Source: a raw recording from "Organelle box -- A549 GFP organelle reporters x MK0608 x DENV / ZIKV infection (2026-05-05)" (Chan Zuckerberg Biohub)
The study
Live human A549 lung adenocarcinoma cells carrying one GFP organelle marker and one mCherry virus reporter are imaged in wells combining the antiviral MK-0608 or its solvent DMSO with no infection, dengue (DENV) or Zika virus. With this marker, the listed movies are uninfected only: DMSO (well B2) or 30 uM MK-0608 (well B3), 16 fields each.

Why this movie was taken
It is one field of the uninfected, vehicle-treated control, well B2; nobody chose it for what it shows. Top left: GFP-SEC61B (endoplasmic reticulum), maximum projection that may not span the whole cell depth. Top right: label-free phase, one plane. Bottom left: mCherry pAL40, a DENV infection sensor; from general knowledge, not the record, such sensors are anchored in the endoplasmic reticulum and move to the nucleus when the viral protease cuts them. Bottom right: merge, GFP green, mCherry magenta. Spinning-disk confocal, 0.353 µm per pixel, gamma 0.7, fixed contrast; brightest parts may saturate. Four frames, at 0, 6, 12 and 18 h after the first; cells can move, divide or detach unseen between them. No bleaching, drift or focus correction. Fields of one well may overlap.

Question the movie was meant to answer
Without virus or antiviral, how do the cells, their endoplasmic reticulum marker and the sensor look, and does anything change over 18 h?

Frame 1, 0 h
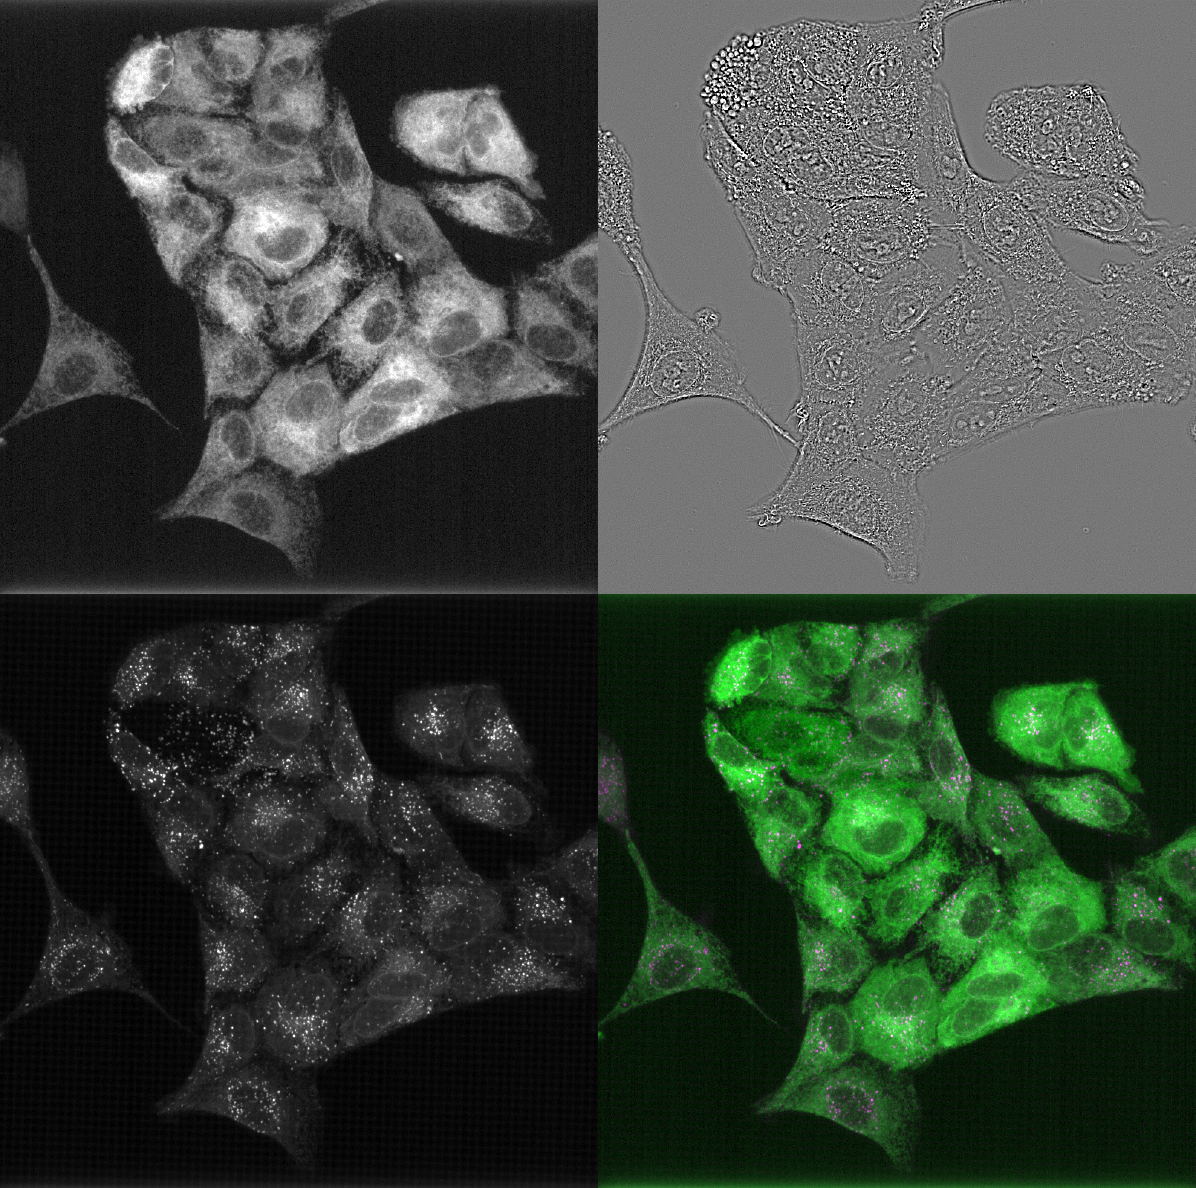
These uninfected A549 lung carcinoma cells form a spread epithelial island with a few outlying cells, and they show the resting state against which infection or drug would be judged. SEC61B belongs to the channel that passes new proteins into the endoplasmic reticulum (ER), so its GFP tag marks the ER membrane. Here it fills the cytoplasm, is densest around the nucleus, thins to a lacy network at some cell edges, and outlines the nuclear envelope, which is continuous with the ER. Its level differs from cell to cell, probably through unequal expression and cell thickness.

Sensors of this kind are held at the ER until the dengue protease releases them to the nucleus (PMC9640912). In most cells a weak cytoplasmic sensor signal surrounds slightly darker nuclei, some with a faint rim, so I see no sign of cleavage; the signal over nuclei may come from ER above and below them. Bright puncta cluster beside nuclei; they may be lysosomes, where mCherry is known to stay fluorescent (PMC3931630), or autofluorescent granules. One cell near the island's upper edge has almost no diffuse sensor yet contains puncta, so puncta alone do not report sensor level. It already holds two touching nuclei.

Most cells are flat, with clear nucleoli in phase. At the upper corner, an ER-bright cell is crowded with round vesicles or blebs, possibly stress, and SEC61B lines partition its nucleus. One nucleus of the ER-bright pair beyond the gap is lobed too, so irregular nuclei belong to this starting population.

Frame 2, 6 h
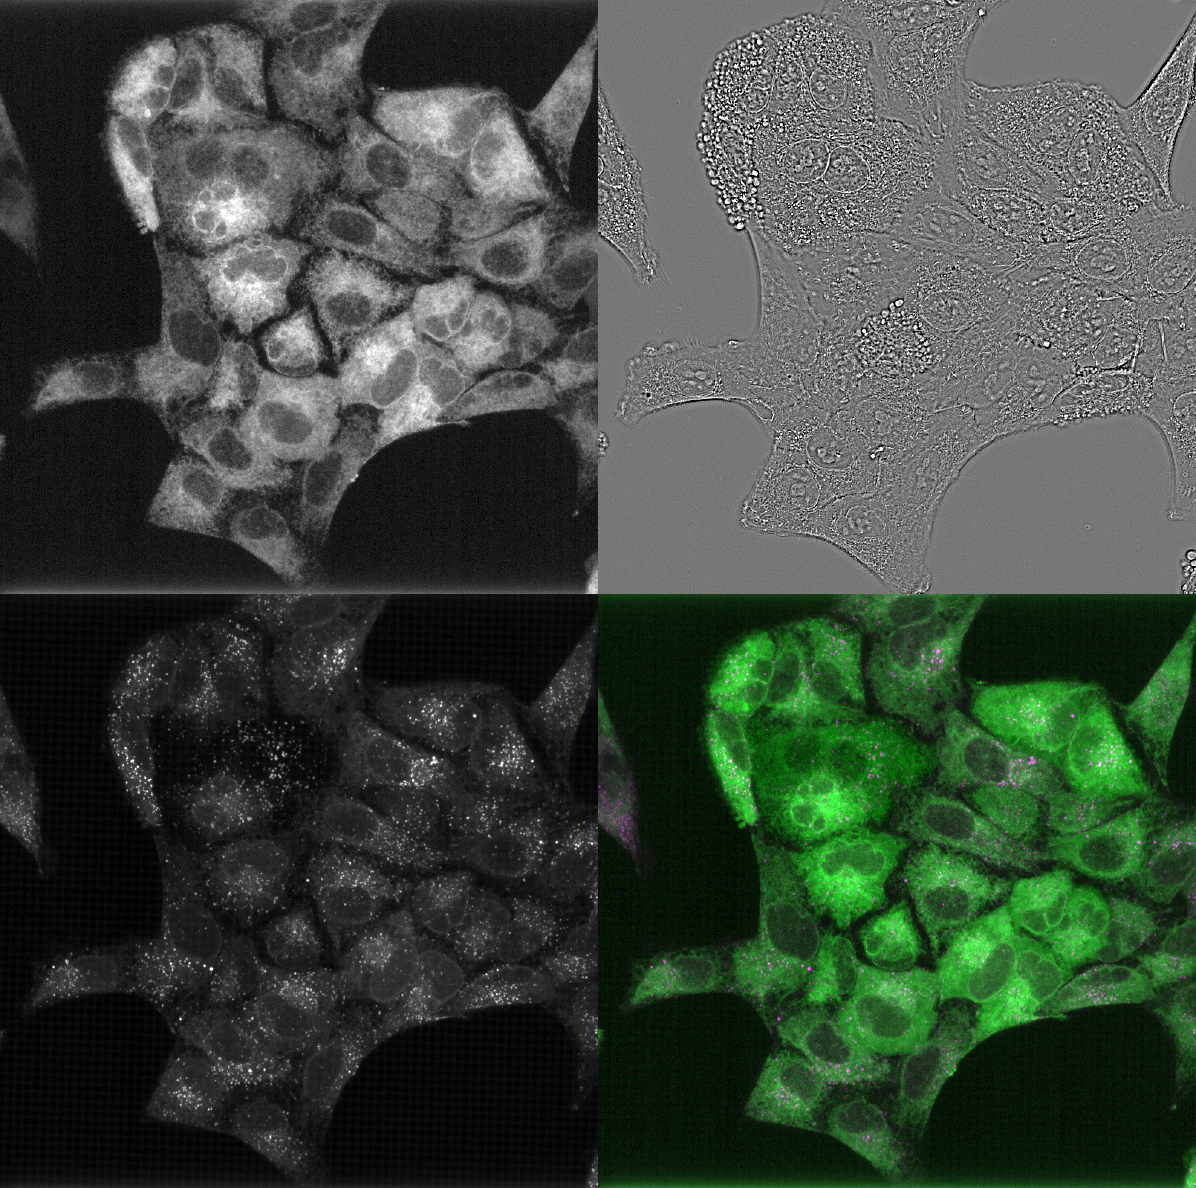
The island is closing up by migration and probably some proliferation. The gap that separated the ER-bright pair from the main sheet is gone, and more cells touch, though some entered from outside the field; cells cover about 57% of the field, up from 48%. The spread cell on the left, which touched the island only by a long thin process, has probably drawn in along it: an elongated cell broadly joined to the island now has its nucleus within about 10 µm of the earlier one. Six hours is too long to be sure it is the same cell.

Nuclei divided into lobes or small compartments, each outlined by SEC61B, are now evident in more ER-bright cells than at 0 h, when the upper-corner cell and one of the pair already had them. Two such cells lie side by side, as daughters might. I suspect recent mitosis with faulty nuclear reassembly, but no division was caught and nothing marks DNA. In other cultured cells, ER wrapped around misaligned chromosomes makes missegregation and micronuclei more likely (PMC9066052). Blebs or vesicles now also cover the cell below the upper-corner one, a compact cell inside the island, and a cell just visible at the lower corner of the field.

The sensor shows no nuclear build-up, even in lobed nuclei. The sensor-poor cell, still binucleate, has spread and still carries puncta.

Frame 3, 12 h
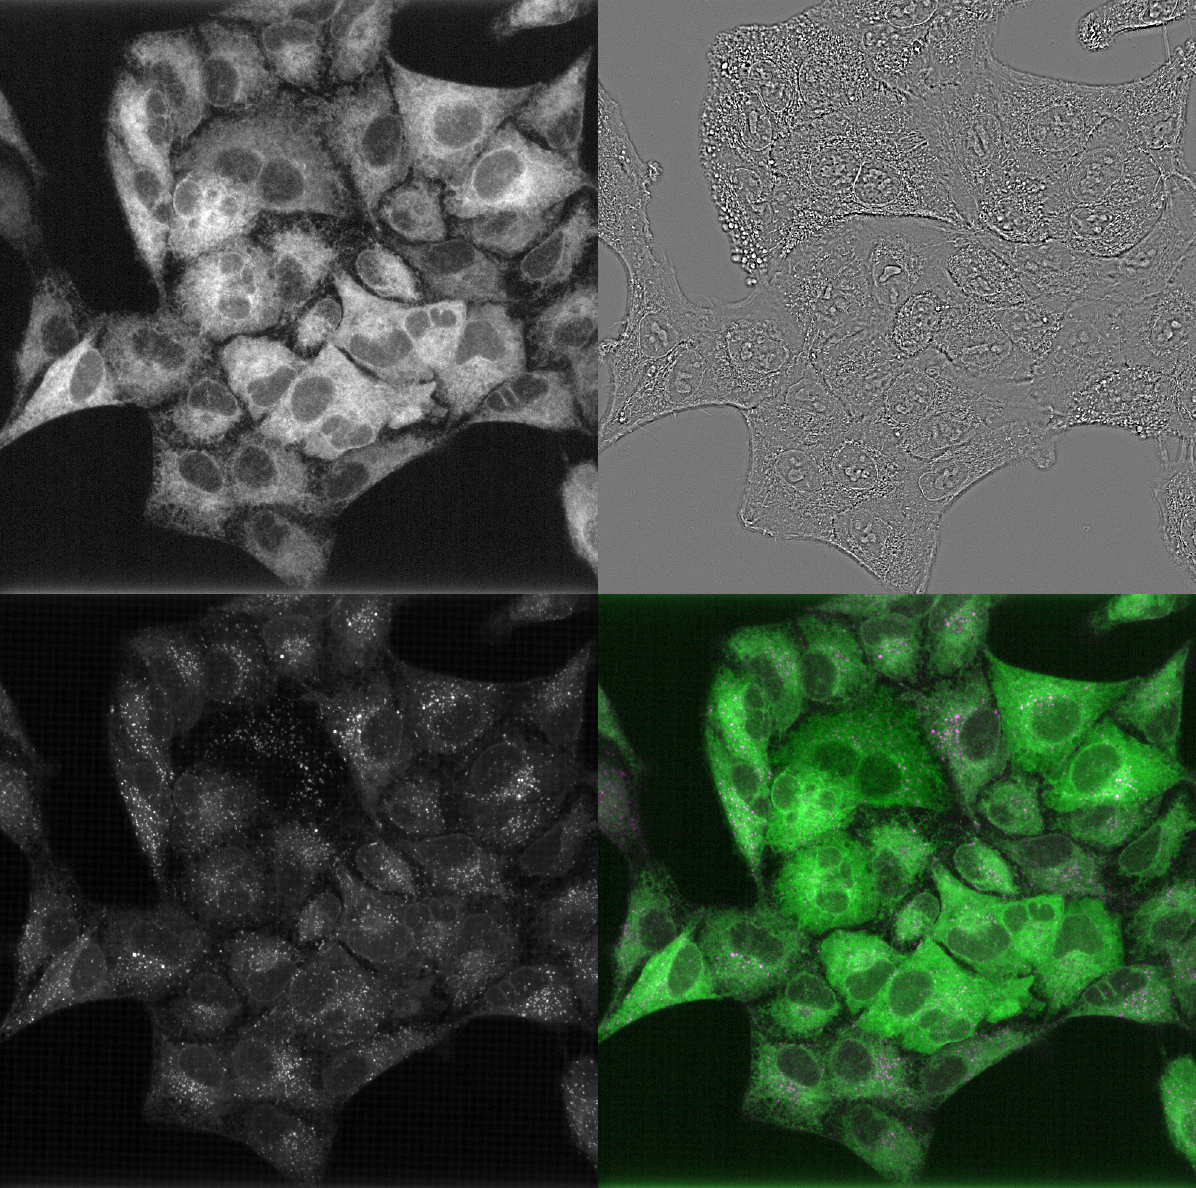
The island keeps rearranging as a connected sheet, and its most stressed-looking cells have calmed. The bleb-covered cells along the upper corner have probably slid down the island's edge and are now flatter, with large vesicles or blebs mainly at the lower cell's tip, and no heavily blebbed cell remains inside the island. The compact one may have spread or become one of the small oval cells there; I cannot link it securely. This favours reversible blebbing, perhaps after rounding or division, over the sustained stress suggested earlier.

The divided nuclei are more lasting. The cell beside the sensor-poor one, and its neighbour below, still have several SEC61B-lined compartments, so this is not just brief envelope reassembly. Straight SEC61B lines cross a nucleus at the lower right edge, in a cell with only moderate SEC61B; these could be envelope folds or thin partitions, and they show that divided-looking nuclei are not limited to the brightest cells. The sensor-poor cell still holds two nuclei in one cytoplasm, consistent with earlier failed cytokinesis or fusion.

On the left, more cells have bridged to the island. The sensor remains cytoplasmic, with no nuclear build-up, even in these abnormal cells. Its brightest puncta are fewer than half as many as at 0 h while the diffuse signal is unchanged, so the puncta are fading separately from the ER pool.

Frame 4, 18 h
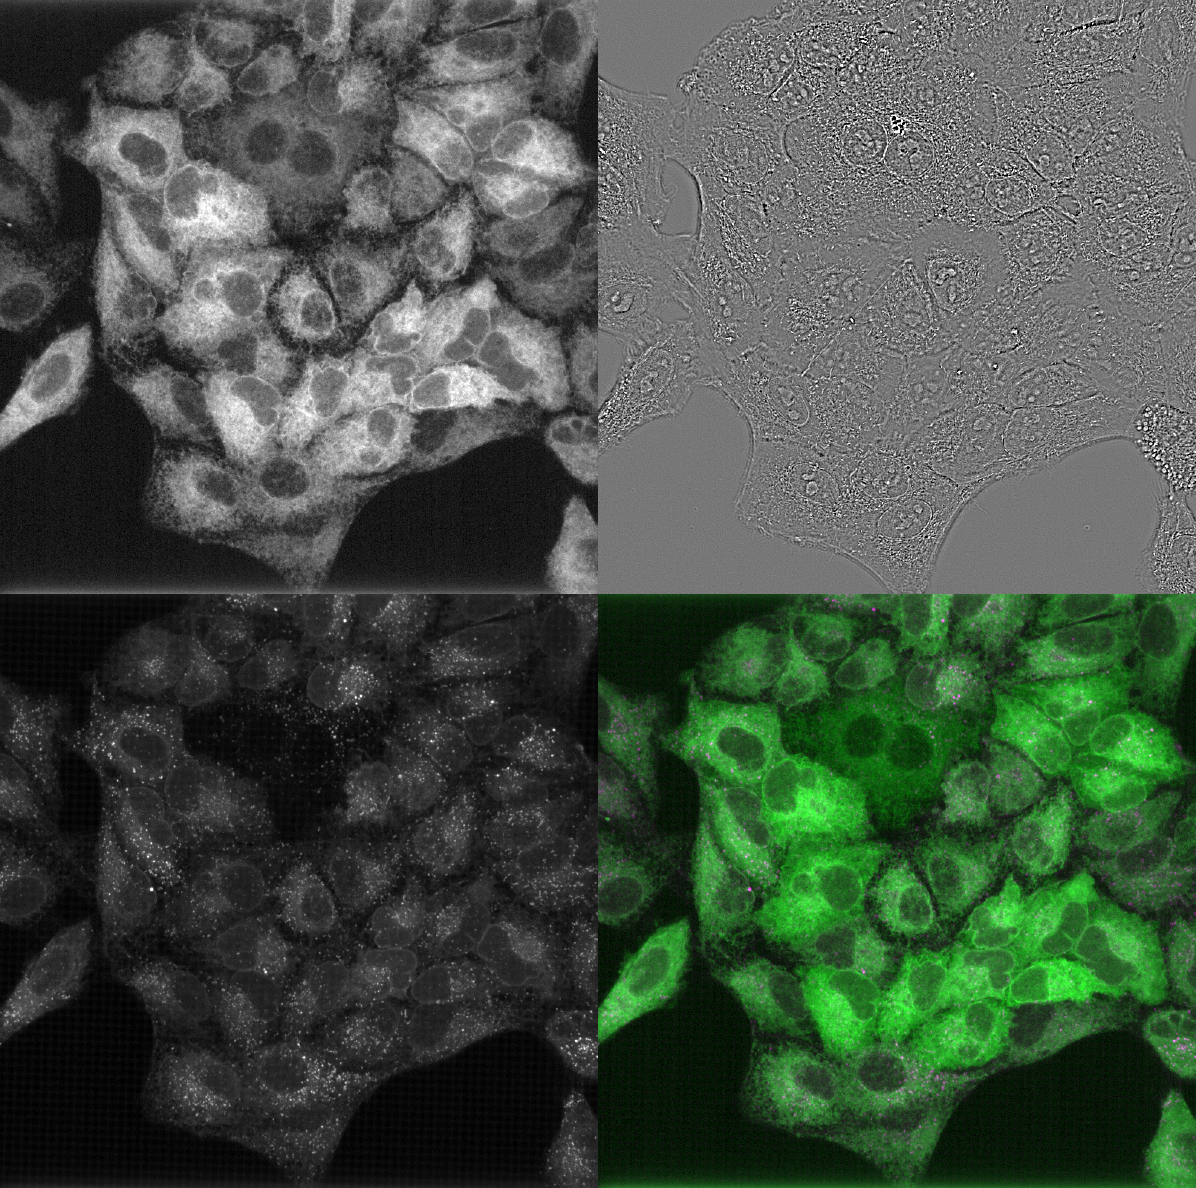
The island is becoming more continuous and crowded, probably through both migration and division; cells cover about 74% of the field, up from 65% at 12 h. Cells now fill the upper-right gap, and those on the left have spread close to the sheet. Where two ER-bright cells lay at the upper right, about four smaller ones now cluster, and the lower ER-bright group also holds more, smaller cells. Both fit daughters inheriting the same high SEC61B level, although no mitosis was caught and arrivals are possible. No beaded cell is left along the upper corner.

The divided nuclei look less fixed than I suggested at 12 h: the two neighbours near the sensor-poor cell now show mainly one large compartment with smaller ones. Compartments may have fused or shifted, or the cells may have divided. Several nuclei in the lower ER-bright group are still lobed or partitioned. At the lower right, a vesicle-packed cell with a partitioned nucleus may be the one with lines earlier.

The sensor still shows no nuclear build-up, so an uncleaved baseline persists at every time sampled despite growth, rearrangement and odd nuclei. Sensor puncta keep dimming across the field while the diffuse signal holds steady. The sensor-poor cell, still binucleate, shows this clearly, with roughly half as many detectable puncta as at 12 h.

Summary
Uninfected A549 cells spread, rearrange and probably proliferate while keeping an extensive endoplasmic reticulum (ER) and an apparently uncleaved virus sensor. SEC61B marks ER membrane from the nuclear envelope to the lacy periphery. Sensors like this one stay at the ER until the dengue protease frees them to enter nuclei (PMC9640912).

At 0 h the cells form an island with gaps and outlying cells; a few ER-bright nuclei are already lobed or partitioned and one sensor-poor cell is binucleate. By 6 h the upper-right pair has joined the sheet, more ER-bright cells show compartmented nuclei, and blebs or vesicles cover three cells and another at the field's edge. By 12 h the cells along the upper corner have flattened, the beaded cell inside the island can no longer be identified, and compartmented nuclei remain. By 18 h the sheet is more crowded, and clusters of smaller ER-bright cells suggest division, although no mitosis was caught and arrivals are possible. A vesicle-packed cell lies at the lower right edge. The sensor remains around slightly darker nuclei throughout, while its puncta fade steadily.

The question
Partly answered. All four frames show the baseline: SEC61B fills the cytoplasm and outlines nuclei at unequal levels between cells, and weak diffuse sensor plus puncta surround nuclei without visible nuclear build-up. Things do change: cells cover about 48% of the field at 0 h and 74% at 18 h, abnormal nuclei are present from the start and more evident from 6 h, and blebbing comes and goes in individual cells. ER distribution shows no field-wide collapse and its typical brightness barely changes. The brightest sensor puncta fall about fourfold in number by 18 h, while the diffuse sensor stays level and the puncta stay as sharp, so focus loss is unlikely. Two other fields of this well and one antiviral-treated field fade likewise. Bleaching of a long-lived store, while new sensor replenishes the ER, would fit, as would turnover or dilution among daughters. These few fields at six-hour spacing cannot establish rates or rule out brief events. Without infected cells, they also cannot show that this sensor would respond.

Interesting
1. Compartmented nuclei are most obvious here in ER-bright cells, but a nucleus in a moderate cell is divided too, and one antiviral-treated field has many in cells of ordinary SEC61B level. They may therefore be a trait of this cell line, with bright envelopes simply easier to see, rather than an effect of high SEC61B. ER wrapping of stray chromosomes can produce micronuclei in other cells (PMC9066052). The compartments are clear; the cause, and whether each holds DNA, is uncertain. Score nuclei with DNA and lamin stains against SEC61B level, including unlabelled parental cells, and film mitosis every few minutes.

2. The sensor-poor cell holds two nuclei from 0 to 18 h and keeps puncta despite almost no diffuse sensor. It may have lost or silenced the reporter, with puncta being old lysosomal mCherry or autofluorescence. Its detectable puncta stay near 50 until 12 h and then halve, in line with the field-wide fading. Confidence is high for the pattern and low for its origin. Stain lysosomes, image reporter-free cells, measure reporter DNA and RNA, and compare puncta in fields exposed to light only at 18 h.

3. Blebs or vesicles probably subside in the upper-corner cells by 12 h and are gone from there at 18 h, while another such cell is present elsewhere. This could be recoverable stress or spreading after division. Confidence is moderate for reversibility, low for cause. Use faster imaging with membrane and caspase reporters, varying the light dose.

